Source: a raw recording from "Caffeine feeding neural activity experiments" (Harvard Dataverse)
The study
Five starved, tethered female Drosophila were imaged in 4-min trials before, during and after drinking sucrose alone (one fly) or sucrose with 8 mg/ml (one fly) or 40 mg/ml caffeine (three flies), to follow neural activity around caffeine feeding. Controls are pre-feeding trials and the sucrose-only fly; trials of one fly are repeated measures.

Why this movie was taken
It is a post-feeding trial of the only low-caffeine fly, on an air-supported ball, starting 14.3 min after the start of its feeding trial (8 mg/ml caffeine + 8 mg/ml sucrose). No feeding occurs here. All neurons express GCaMP6f (calcium) and tdTomato (anatomy). Top left: two-photon cross-section of the cervical connective, dorsal up (inferred), axons as ellipses, paired giant fibres at the dorsal midline; GCaMP green, tdTomato magenta, not motion-corrected. Top right: motion-corrected GCaMP dF/F (black 0 or less, blue 40%, red 100%, orange 200%, yellow 300%, white 400% or more) relative to this trial's dim frames; residual motion can mimic signal, mainly at edges. Bottom: synchronised side camera, head right. 243 frames, 0.986 s each (0-239.5 s), each averaging 16 scans, so fast events and steps are not resolved and moving legs or ball blur. About 0.48 µm/px across.

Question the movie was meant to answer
What does activity across the connective look like at this time after low-dose caffeine feeding, and how does it relate to the fly's behaviour?

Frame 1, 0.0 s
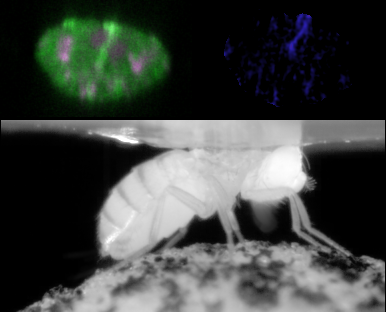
The cervical connective is the fly's neck cable: descending axons carry commands from the brain to the motor circuits of the ventral nerve cord, and ascending axons report body and leg state back. Spikes let calcium into these axons and brighten GCaMP6f, while tdTomato marks anatomy regardless of activity. In cross-section, the paired giant fibres, which drive escape, are the two large, GCaMP-poor profiles flanking the dorsal midline. Caffeine is best known as an adenosine-receptor blocker, but in flies it cuts night sleep without the one known adenosine receptor and depends on dopamine signalling [PMC4751479], so a swallowed dose could alter this traffic once absorbed. This trial asks what the traffic looks like about 14 min after a low dose.

The fly is standing, its legs and the ball's texture sharp enough to rule out sustained walking. A faint, blurred lobe beneath the head is probably the proboscis moving during the averaged second. The abdomen is swollen and its pale side wall stretched, consistent with a recent meal. Most axons sit near this trial's baseline; only the oblique strip between the giant fibres and scattered ventral streaks rise weakly, well below 100% dF/F. The connective is therefore quiet, though one frame cannot show a caffeine effect.

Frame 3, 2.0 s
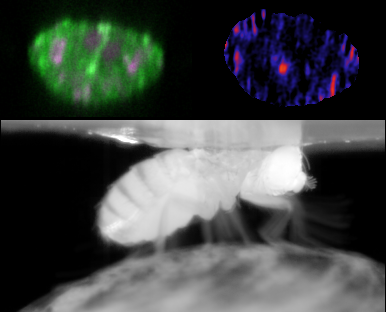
The fly goes from standing to vigorous leg movement, probably walking, and traffic in the neck connective rises with it. By 1.0 s the ball's texture and several legs have blurred. By 2.0 s the forelegs sweep repeatedly ahead of the head, the abdomen tip has lifted off the ball and the lobe beneath the head is gone.

A compact axon group below the giant fibres, at the ventral end of the oblique strip, climbs past 100% dF/F in the first moving frame and stays high, while the strip's dorsal part fades. Lateral axons on both sides then join, so this is not a uniform brightening. In other flies, walking recruits both descending command axons and ascending axons reporting behavioural state; these frames cannot separate the two or show which came first. The central focus also brightens in raw GCaMP, but the vertical streaks near the edges could partly be motion. The giant fibres show no clear rise. Movement alone could explain this recruitment, without caffeine.

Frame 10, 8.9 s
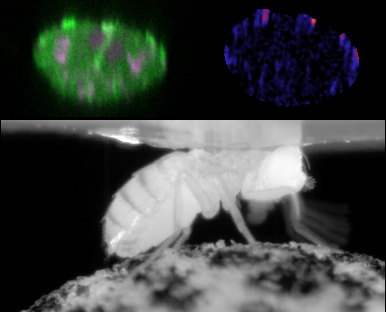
The fly stops walking, and the walking-linked traffic in its neck connective falls away with it. While the legs and ball stay blurred, the abdomen curls tip-down under the body, swinging most by 5.9 s. The axon focus below the giant fibres stays high through this, weakens at 6.9 s as the hind legs plant and the abdomen uncurls, and is at baseline by 7.9 s, when the ball is sharp. The focus also fades in raw GCaMP. A fall within about two seconds fits firing that ends with the bout plus the indicator's decay, and argues against a lasting, caffeine-like elevation in these axons.

The fly is not fully still: a foreleg keeps sweeping ahead of the planted one, and the probable proboscis lobe reappears under the head at 8.9 s. Small dorsal-edge axon groups now brighten, also in raw GCaMP, so other axons may be active with these movements, possibly grooming or proboscis extension. Tissue shift at that edge could contribute. The giant fibres remain dim.

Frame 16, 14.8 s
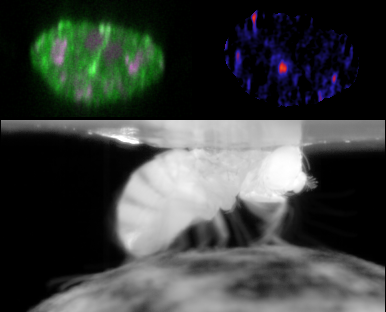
The fly rests for several seconds and then moves vigorously again, probably walking, and the same central axon group is recruited a second time. As the foreleg sweep slows and ends by 11.9 s, traffic settles near baseline. Leg repositioning at 12.9 s and slight blurring at 13.9 s leave the focus below the giant fibres dim. At 14.8 s legs and ball blur, the abdomen curls under, and the focus passes 100% dF/F, also brightening in raw GCaMP. This repeat strengthens the link to whole-body movement, though ascending and descending axons remain unseparated. Quiet between bouts argues against a sustained caffeine-driven rise here. Lateral spots are less secure because tissue shifts, and the giant fibres stay dim.

The dorsal-edge dF/F fades while those axons stay bright in raw GCaMP and the lobe beneath the head persists, so my earlier link to proboscis movement now looks weak; tissue shift is a likelier explanation.

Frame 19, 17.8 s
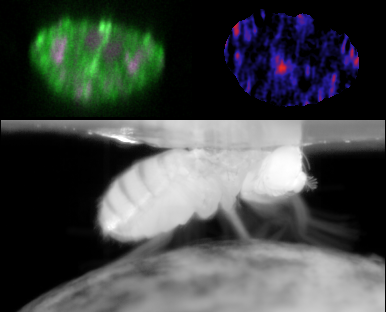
The fly keeps moving for about three seconds, and the axon group below the giant fibres stays recruited, above 100% dF/F through 16.8 s. It stays high while the abdomen uncurls from under the body and extends backward. The focus is therefore not simply following abdominal posture and fits the movement bout as a whole better.

By 17.8 s the movement is changing. The hind and one middle leg are drawn more clearly and seem to be bearing weight, while the forelegs still sweep ahead of the head. This could be a slowing walk or a shift to foreleg-led movement. The focus becomes broader and weaker, also in raw GCaMP, as it would if firing were beginning to fall, although the vertically smeared cross-section could dilute it too.

Dorsal midline and lateral-edge axons now rise, some also brighter in raw GCaMP. A different axon set may accompany foreleg movement, but tissue motion is an equally good explanation at these edges. The giant fibres stay dim, and no caffeine effect is separable from movement.

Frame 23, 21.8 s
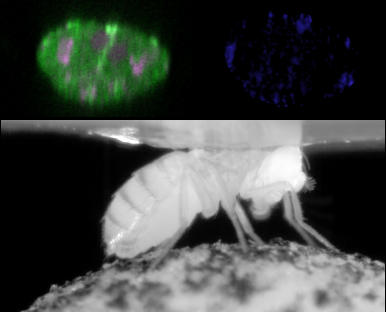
The fly stops walking in stages, and the axon focus below the giant fibres falls silent with the walking stage rather than with the last leg movement. By 18.8 s the ball is slowing and the focus has nearly gone. By 19.8 s the ball is sharp and the hind legs planted, yet the forelegs keep sweeping ahead of the head through 20.8 s while the focus stays near baseline. These axons therefore seem tied to walking or whole-body effort rather than foreleg movement alone, which may be grooming or reaching.

The lateral axons also fade while the forelegs still sweep, which weakens my suggestion that a separate set accompanies them. The weak dorsal midline rise outlasts the sweep, so slow activity or tissue shift fits better.

By 21.8 s the forelegs are planted and the probable proboscis extends beneath the head without a clear new axon response. This second post-bout return to near baseline again gives no sign of a sustained caffeine-driven rise within the trial.

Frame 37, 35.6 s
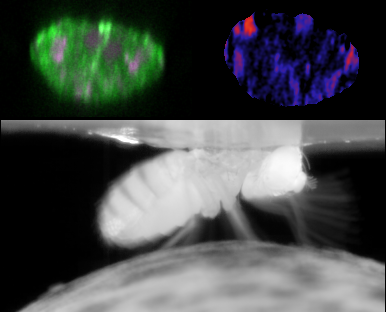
The fly cycles through a short stepping spell, stationary foreleg movement and another bout of probable walking, and the central axon group follows only the multi-leg movement. From 23.8 to 25.7 s several legs and the ball blur, and the focus rises to about 60% dF/F at 24.7 s. From 26.7 to 30.7 s the other legs stay planted while the forelegs sweep, possibly grooming or reaching, and the focus stays near baseline, again separating it from foreleg movement alone. When those sweeps reach head height, at 28.7 and 29.7 s, a ventral group beside the midline rises weakly instead, to about 20-30%.

By 33.6 s the ball turns, the abdomen curls under and the focus passes 100% dF/F, also in raw GCaMP. At 35.6 s the ball still turns but the abdomen extends, the forelegs sweep, and the focus has dropped to about 40% while lateral and dorsal-edge axons rise. My tie to walking as a whole was therefore too broad: these axons may follow one phase of the bout, such as its vigorous start or trunk and hindleg effort.

The edge pattern resembles 17.8 s, so it may be a second axon set or posture-linked tissue shift. The giant fibres stay dim, and no caffeine effect is separable.

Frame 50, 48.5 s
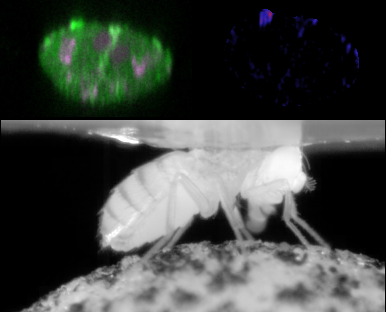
The fly alternates short stepping spells with foreleg sweeping, lifts its forelegs with the proboscis out, then comes to rest, and two different axon sets follow the stepping and the foreleg lift. The focus below the giant fibres passes 100% dF/F at 36.6 s, is near 90% at 37.6 and 41.6 s and about 80% at 43.5 s, each time with several legs blurring under the body and the ball moving. It is silent at 39.6 s, when the forelegs sweep over a still ball, and weak at 44.5 s, when the ball turns strongly but the middle legs stay fairly distinct. Because the focus recurs with the abdomen extended, my suggestion that it marks a bout's vigorous start or trunk effort looks wrong; multi-leg stepping fits better.

At 45.5 and 46.5 s the rear legs stand, the forelegs sweep ahead of the head and the proboscis hangs extended. The focus is silent, and two ventral groups either side of the midline brighten instead, the stronger to about 80%. By 48.5 s the forelegs are planted, the proboscis is still out and the pair is quiet, so foreleg lifting fits it better than extension. In other flies some ascending neurons encode foreleg grooming and others proboscis extension [PMC10076225]. The remaining dorsal-edge signal could be tissue shift. The giant fibres stay dim, and this quiet again shows no sustained caffeine-like rise.

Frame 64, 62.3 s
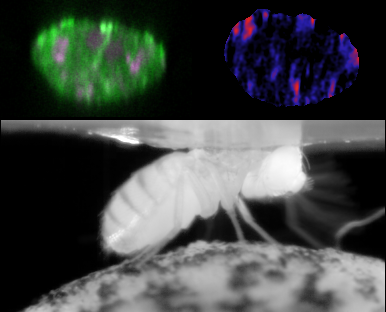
The fly leaves rest for a short burst of stepping, then lifts its forelegs, and the active neck axons switch from the central focus to the ventral pair. It rests with the proboscis extended through 52.5 s. At 53.4 s the visible legs and ball blur and the focus rises to about 40% dF/F; it passes 100% at its centre at 54.4 s and is down to about 25% by 55.4 s, while the ball still turns. A rise spread over two averaged seconds fits a bout starting partway through the first, plus calcium build-up, and supports my tie to multi-leg stepping.

From 56.4 to 59.4 s the hind and middle legs bear weight, the forelegs sweep ahead of the head, and both ventral groups brighten with the focus silent. The proboscis is extended at 56.4 s but withdrawn at 58.4 s, when the pair is strongest, at about 60-70%, so extension is not needed. The pair nearly fades at 60.4 s, when a foreleg sweeps lower; at 62.3 s, with forelegs high again, one side alone returns to about 80%. These axons, the same as at 45.5 s, may carry a command for lifting the forelegs or a report of it. The weak, section-wide rise at 62.3 s could reflect arousal or residual motion. The giant fibres stay dim, and no caffeine effect is separable.

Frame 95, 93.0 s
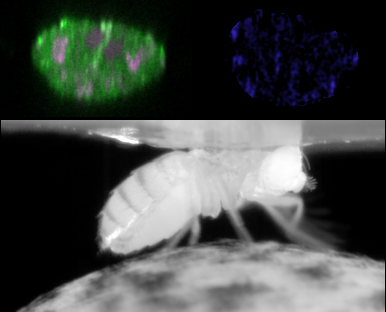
The fly alternates foreleg-led movement with three spells of multi-leg stepping, and each recruits the axons below the giant fibres. At 73.2, 77.2 and 86.1 s the visible legs and the ball blur and the focus passes 100% dF/F at its centre, with the abdomen extended rather than curled. In the second and longest spell it holds near 75% to 80.2 s, then is near baseline by 83.1 s, when the ball is still and a foreleg moves only slightly. At 72.2 s, with the ball just starting to turn and only some legs stepping, it has barely risen; the peak a second later suggests that this was simply the bout's onset.

The ventral pair stays at about 20% or less at 67.3 s despite foreleg sweeping at head height, so lifting the forelegs does not always recruit it. The weak, widespread rise at 88.1 s comes as the third spell ends, with forelegs still sweeping, and is gone by 93.0 s; lingering calcium, arousal or tissue motion could explain it.

At 71.3 and 72.2 s the proboscis extends and dorsal-edge spots reappear, as at 8.9 and 48.5 s, perhaps because extension shifts the neck tissue. The giant fibres stay dim, and no sustained caffeine-like rise appears.

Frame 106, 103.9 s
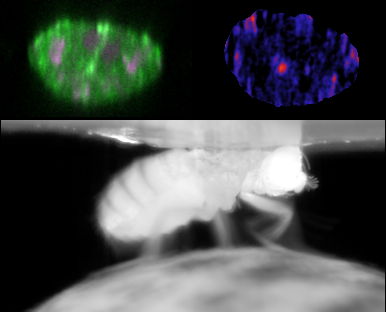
The fly goes from foreleg movement to two vigorous whole-body efforts, and each recruits the axons below the giant fibres. At 95.0 and 97.0 s the forelegs sweep, possibly grooming or reaching, over a still ball with the other legs planted, and the section is almost silent. At 99.0 s the visible legs blur, the abdomen rises and curls, and the focus passes 100% dF/F together with lateral axons on both sides. A similar pattern returns at 103.9 s with the same posture; the focus also brightens in raw GCaMP.

Between these efforts the abdomen extends and the focus falls, to about half its peak at 100.0 s and to about 15-20% at 100.9 and 101.9 s, although the ball turns strongly and some legs still step. I dismissed trunk effort too firmly at 48.5 s: these axons may carry or report a vigorous leg-and-abdomen action, though 77.2 s shows that curling is not required. Dorsal midline axons rise to nearly 60% as the focus fades, so a second axon set may take over, or the tissue may shift with posture. The giant fibres stay dim, and the quiet beforehand still gives no sign of a sustained caffeine-like rise.

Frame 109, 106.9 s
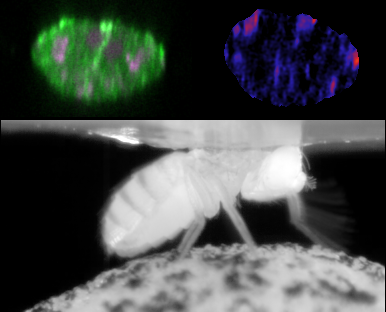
The fly ends its whole-body effort in stages, and activity in the axons below the giant fibres ends with it. At 104.9 s the ball is slowing and the abdomen starting to lower, yet the focus is at least as strong as before, so it outlasts the fully curled posture. By 105.9 s the abdomen is extended, the hind and middle legs are settling, and the focus has weakened to about 65% dF/F. By 106.9 s those legs are planted on a still ball and the focus is down to about 25%, also faded in raw GCaMP, although a foreleg still sweeps ahead of the planted one. Declining firing plus calcium clearance probably accounts for this fall, again separating the focus from foreleg movement alone.

Dorsal midline axons brighten at 105.9 s as the abdomen extends. No proboscis extension is clear, so my proposed link at 72.2 s cannot explain all dorsal signals; posture-linked tissue shift or a second axon set remains possible. The giant fibres stay dim, and the focus's steep fall once the legs stand again argues against sustained caffeine-driven elevation there.

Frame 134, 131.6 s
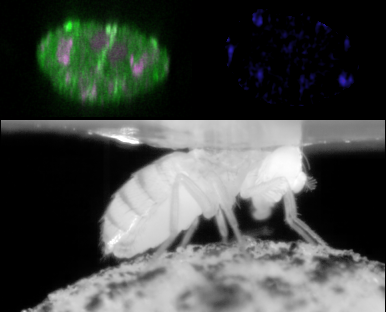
The fly alternates rest, foreleg movement and two more spells of vigorous stepping, and the axons below the giant fibres are recruited with the stepping. The focus passes 100% dF/F at 113.8-114.8 s and again at 121.7-123.7 s, when all visible legs and the ball blur. The abdomen is lifted but not curled, so my leg-and-abdomen idea at 103.9 s now looks too specific; vigorous multi-leg effort is enough. In the second spell the balance shifts: by 124.7 s the focus drops to about 40% while lateral edge signals climb past 100% and the legs still blur, as a second axon set or posture-linked tissue shift would. At 118.8 and 127.7 s the forelegs sweep while the other legs stay planted on a still ball, and the focus is silent.

The fly rests with its proboscis extended at 110.8 and 131.6 s. Both times a dorsal-edge spot and a ventrolateral spot on the opposite side appear over an otherwise quiet section, but the proboscis is just as extended at 119.8 s without them. Extension alone therefore does not explain them, and resting posture or tissue shift remains possible. The giant fibres stay dim, and the quiet rests still show no sustained, caffeine-like rise.

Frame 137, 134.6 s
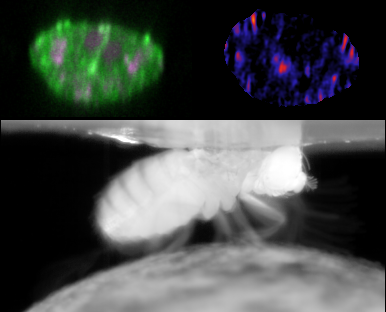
The fly withdraws its proboscis, then breaks from rest into vigorous multi-leg movement, probably walking, and the axons below the giant fibres are recruited again. At 132.6 s the proboscis is largely withdrawn while the legs stay planted on a still ball, and the focus remains at baseline, so no preparatory rise is detectable at this sampling. By 133.6 s legs and ball blur, the abdomen lifts and the focus passes 100% dF/F. It is also bright in raw GCaMP and stays high at 134.6 s, as lateral axons on both sides strengthen; that spread could be growing recruitment, calcium build-up or tissue shift, since the whole section moves and changes outline.

The dorsal-edge and ventrolateral resting spots outlast the proboscis withdrawal, so resting posture or slow calcium decay now fits them better than extension itself. The giant fibres stay dim. This movement-timed rise from a quiet baseline needs no caffeine explanation.

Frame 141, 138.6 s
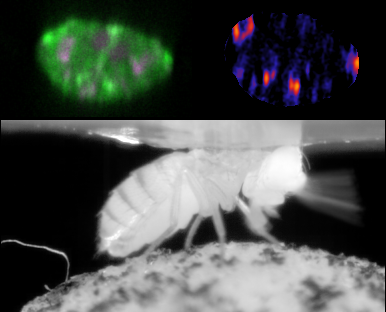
The fly stops walking and lifts its forelegs, and the active axons switch from the walking-linked focus to the ventral pair. The focus has fallen to about 40% dF/F by 135.6 s, although the ball still turns, which again separates it from ball motion. At 136.6 s, amid strong motion and a weak, section-wide rise, two ventral groups about equally spaced either side of the midline are already brightening. By 137.6 s the hind and middle legs are planted while the forelegs sweep high, and the pair reaches about 70%. At 138.6 s, with the forelegs at head height and the proboscis extended, both groups exceed 100%, while the focus is near baseline. The pair also brightens in raw GCaMP while tdTomato there changes little, so firing is likelier than motion.

The same pair appeared with lifted forelegs at 45.5 s and from 56.4 to 59.4 s, once with the proboscis withdrawn, so foreleg lifting is its steadier partner; this is its strongest response so far. In other flies, ascending neurons encode foreleg-dependent grooming [PMC10076225], and descending commands are equally possible. Dorsolateral and lateral-edge signals rise with it but are less secure on a reshaped section. The giant fibres stay dim, and caffeine's role is unresolved.

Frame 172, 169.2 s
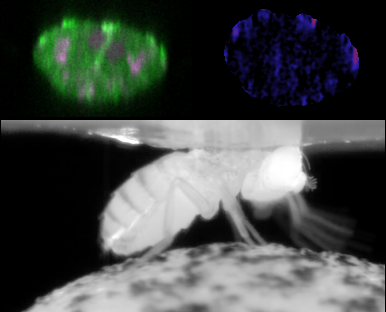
The fly ends its raised-foreleg action, rests, then breaks into vigorous stepping, and a different axon set accompanies each active phase. The ventral pair stays recruited through 143.5 s while the forelegs sweep at head height, though one side has by then weakened to about 40% dF/F against 90%. It dips at 140.5 s, when the forelegs drop slightly and the proboscis withdraws, and recovers as they rise again. By 145.5 s a foreleg is planted and the pair has gone, although the proboscis stays extended to 149.4 s. It also stays silent at 154.4 and 169.2 s, when forelegs sweep lower with a blurred lobe, probably the proboscis, beneath the head. Lifting or holding a foreleg high therefore fits the pair better than proboscis extension, as a command or sensory report.

Brief shifts of several legs raise the focus below the giant fibres to about 50% at 151.4 and 161.4 s. From 164.3 to 167.3 s legs and ball blur and the focus stays above 100% at its centre, then is near baseline by 169.2 s.

The dorsal-edge spot is strongest at 158.3 and 159.3 s with the proboscis nearly withdrawn, again favouring resting posture or tissue shift over extension. The giant fibres stay dim, and the near-silent rest shows no sustained caffeine-like rise.

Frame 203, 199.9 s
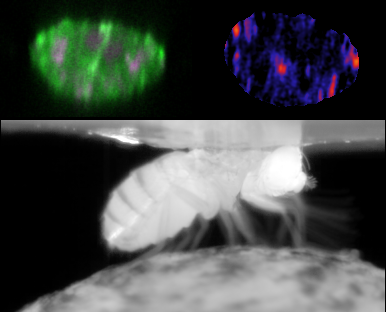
The fly moves from foreleg sweeping through three stepping spells, and the axons below the giant fibres are recruited in each. In the first the focus builds from about 55% dF/F at 182.1 s to above 100% at 184.1 s; after a quiet pause it passes 100% again at 192.0-194.0 s, with the abdomen curled at the start, and at 196.9-199.9 s. Several legs and the ball blur each time, and raw GCaMP brightens too. At 179.1 s the ball turns strongly while most visible legs stay distinct, and the section is almost silent. Ball motion alone therefore does not drive these axons. In the lull at 195.0 and 196.0 s, with forelegs sweeping and the other legs barely blurred, the focus falls to about 20-35%, consistent with activity that follows multi-leg effort plus calcium decay.

A ventrolateral streak on one side recurs in these spells, as a stepping-linked group or motion would. A dorsal-edge spot appears with foreleg sweeping at 174.2 and 177.2 s but is absent at rest at 190.0 s, so my resting-posture explanation looks too simple; tissue shift remains likely.

The giant fibres stay dim, and the quiet at 190.0 s again shows no sustained caffeine-like rise.

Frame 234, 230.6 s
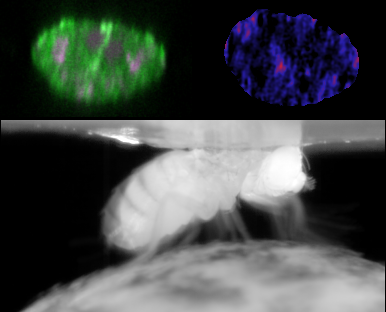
The fly pauses to sweep its forelegs, then moves vigorously for most of the interval with two short stops, and the axons below the giant fibres follow the effort. At 204.9 s the hind and middle legs stand on a still ball and the focus is silent. It passes 100% dF/F through 206.8-210.8 s, mostly with the abdomen curled under, and at 219.7-222.7 s, beginning with the abdomen extended. It is weaker, about 45-75%, from 211.8 to 216.7 s and at 225.6 s, when legs and ball still blur with the abdomen extended. It falls to about 20-30% as the ball stops at 223.7-224.7 s and slows at 227.6 s. Trunk flexion may add to this activity, but 219.7 s shows again that curling is not required.

At 217.7 s the forelegs sweep high while the ball turns, and the ventral pair returns, to about 50-65%, as the focus dips to about 30%. Section-wide dF/F peaks near 215.7 s, led by lateral and ventrolateral edges, as a second axon set or posture-linked tissue shift would. At 230.6 s the focus is modest. The giant fibres stay dim. The silence at 204.9 s argues against sustained caffeine-driven elevation, and the frequent movement afterwards cannot be assigned to caffeine from one fly.

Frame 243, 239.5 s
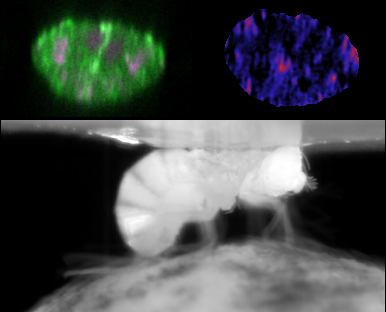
The fly drives into a sustained whole-body effort that lasts to the end of the trial, and the axons below the giant fibres stay recruited throughout it. The focus passes 100% dF/F at 231.6 s, also brightening in raw GCaMP, while the abdomen is still extended. By 233.6 s the abdomen is curled under, the ball blurs strongly and the hind legs sweep far behind the body, perhaps pushing or kicking. The focus holds near or above 100% through 238.5 s and dips only to about 80% in the last second, with the abdomen still curled. At about eight seconds this is its longest recruitment of the trial, matching its longest unbroken effort. Activity that starts before the curl and persists with it fits leg and trunk effort better than the posture itself.

Lateral-edge signals rise modestly at the end, when tissue shift is equally plausible. The giant fibres stay dim. Across the trial, this central activity mostly tracked vigorous movement and returned to baseline between bouts; any caffeine effect on movement frequency or response size needs comparison with pre-feeding and sucrose trials.

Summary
The cervical connective carries descending commands from the brain and ascending reports from the nerve cord. Axons that fire take up calcium, so GCaMP6f brightens.

The fly alternated rest, foreleg sweeping and vigorous multi-leg stepping. A compact axon group below the giant fibres passed 100% dF/F in about 22 spells, nearly every strong effort (1.0–5.9, 14.8–17.8, 33.6, 36.6–37.6, 41.6, 54.4, 73.2, 77.2, 86.1, 99.0, 103.9–104.9, 113.8–114.8, 121.7–123.7, 133.6–134.6, 164.3–167.3, 184.1, 192.0–194.0, 196.9–199.9, 206.8–210.8, 219.7–222.7, 229.6 and 231.6–238.5 s). It fell to 25% or less within about two seconds of several stops (7.9, 19.8, 106.9 s), as expected if firing ends and calcium is cleared. It stayed quiet when the forelegs swept while the other legs stood (95.0, 204.9 s).

A ventral pair of groups was recruited instead when the forelegs were lifted ahead of the head (45.5–46.5, 56.4–59.4, strongest at 136.6–143.5, and 217.7–218.7 s). The giant fibres stayed dim. The fly was still in vigorous effort at the end (239.5 s), with the abdomen curled.

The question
This movie answers the descriptive part fairly clearly and the caffeine part not at all. About 14–18 min after the low dose, activity was intermittent, spatially patterned and mostly tied to movement: near-silent during standing (21.8, 190.0 s), focal during vigorous effort (77.2, 133.6, 231.6 s), and ventral during foreleg lifting (58.4, 138.6 s). Section-wide dF/F averaged about 5% with the ball still and 15% with it moving, peaking at 32% (215.7 s), and no intense activity filled the section. A different, unfed fly from this dataset gives nearly the same values (5%, 15%, peak 32%), has a weaker movement-linked group below its giant fibres, and also moved for about four-fifths of its last minute, as this fly did. None of these features therefore needs caffeine. Repeated return to baseline argues against elevation varying within the trial, but dF/F is relative to the trial's own dim frames, so a constant shift in calcium would be hidden. Any caffeine effect needs this fly's earlier trials and the sucrose control, and one fly cannot establish a dose effect.

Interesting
1. The ventral pair returned in at least four episodes of lifted forelegs, once with the proboscis withdrawn (58.4 s), and was silent with the proboscis out and the forelegs down (148.5 s); one high sweep barely recruited it (67.3 s). It may command that action or report it, as foreleg-grooming ascending neurons do in other flies [PMC10076225]. I am fairly confident that the activity is real, because raw GCaMP rises while tdTomato hardly changes, but not of its meaning. Split-GAL4 imaging with 3D leg tracking, then optogenetic activation, would test this.

2. The central focus dissociates from ball motion (quiet at 101.9 and 179.1 s) and from abdominal curl (high while extended at 77.2 and 219.7 s). It may encode effort or behavioural state. I am moderately confident. Imaging ascending and descending lines separately, with regression on leg and abdomen kinematics, would test this.

3. The fly often extended its proboscis at rest (48.5, 110.8, 131.6 s) with a swollen abdomen, while dorsal-edge signals came and went independently (absent with extension at 119.8 s, strong without it at 158.3 s). This could reflect post-meal state or tissue shift. I have low confidence in a neural link. tdTomato-ratio analysis and fed versus unfed trials would test it.

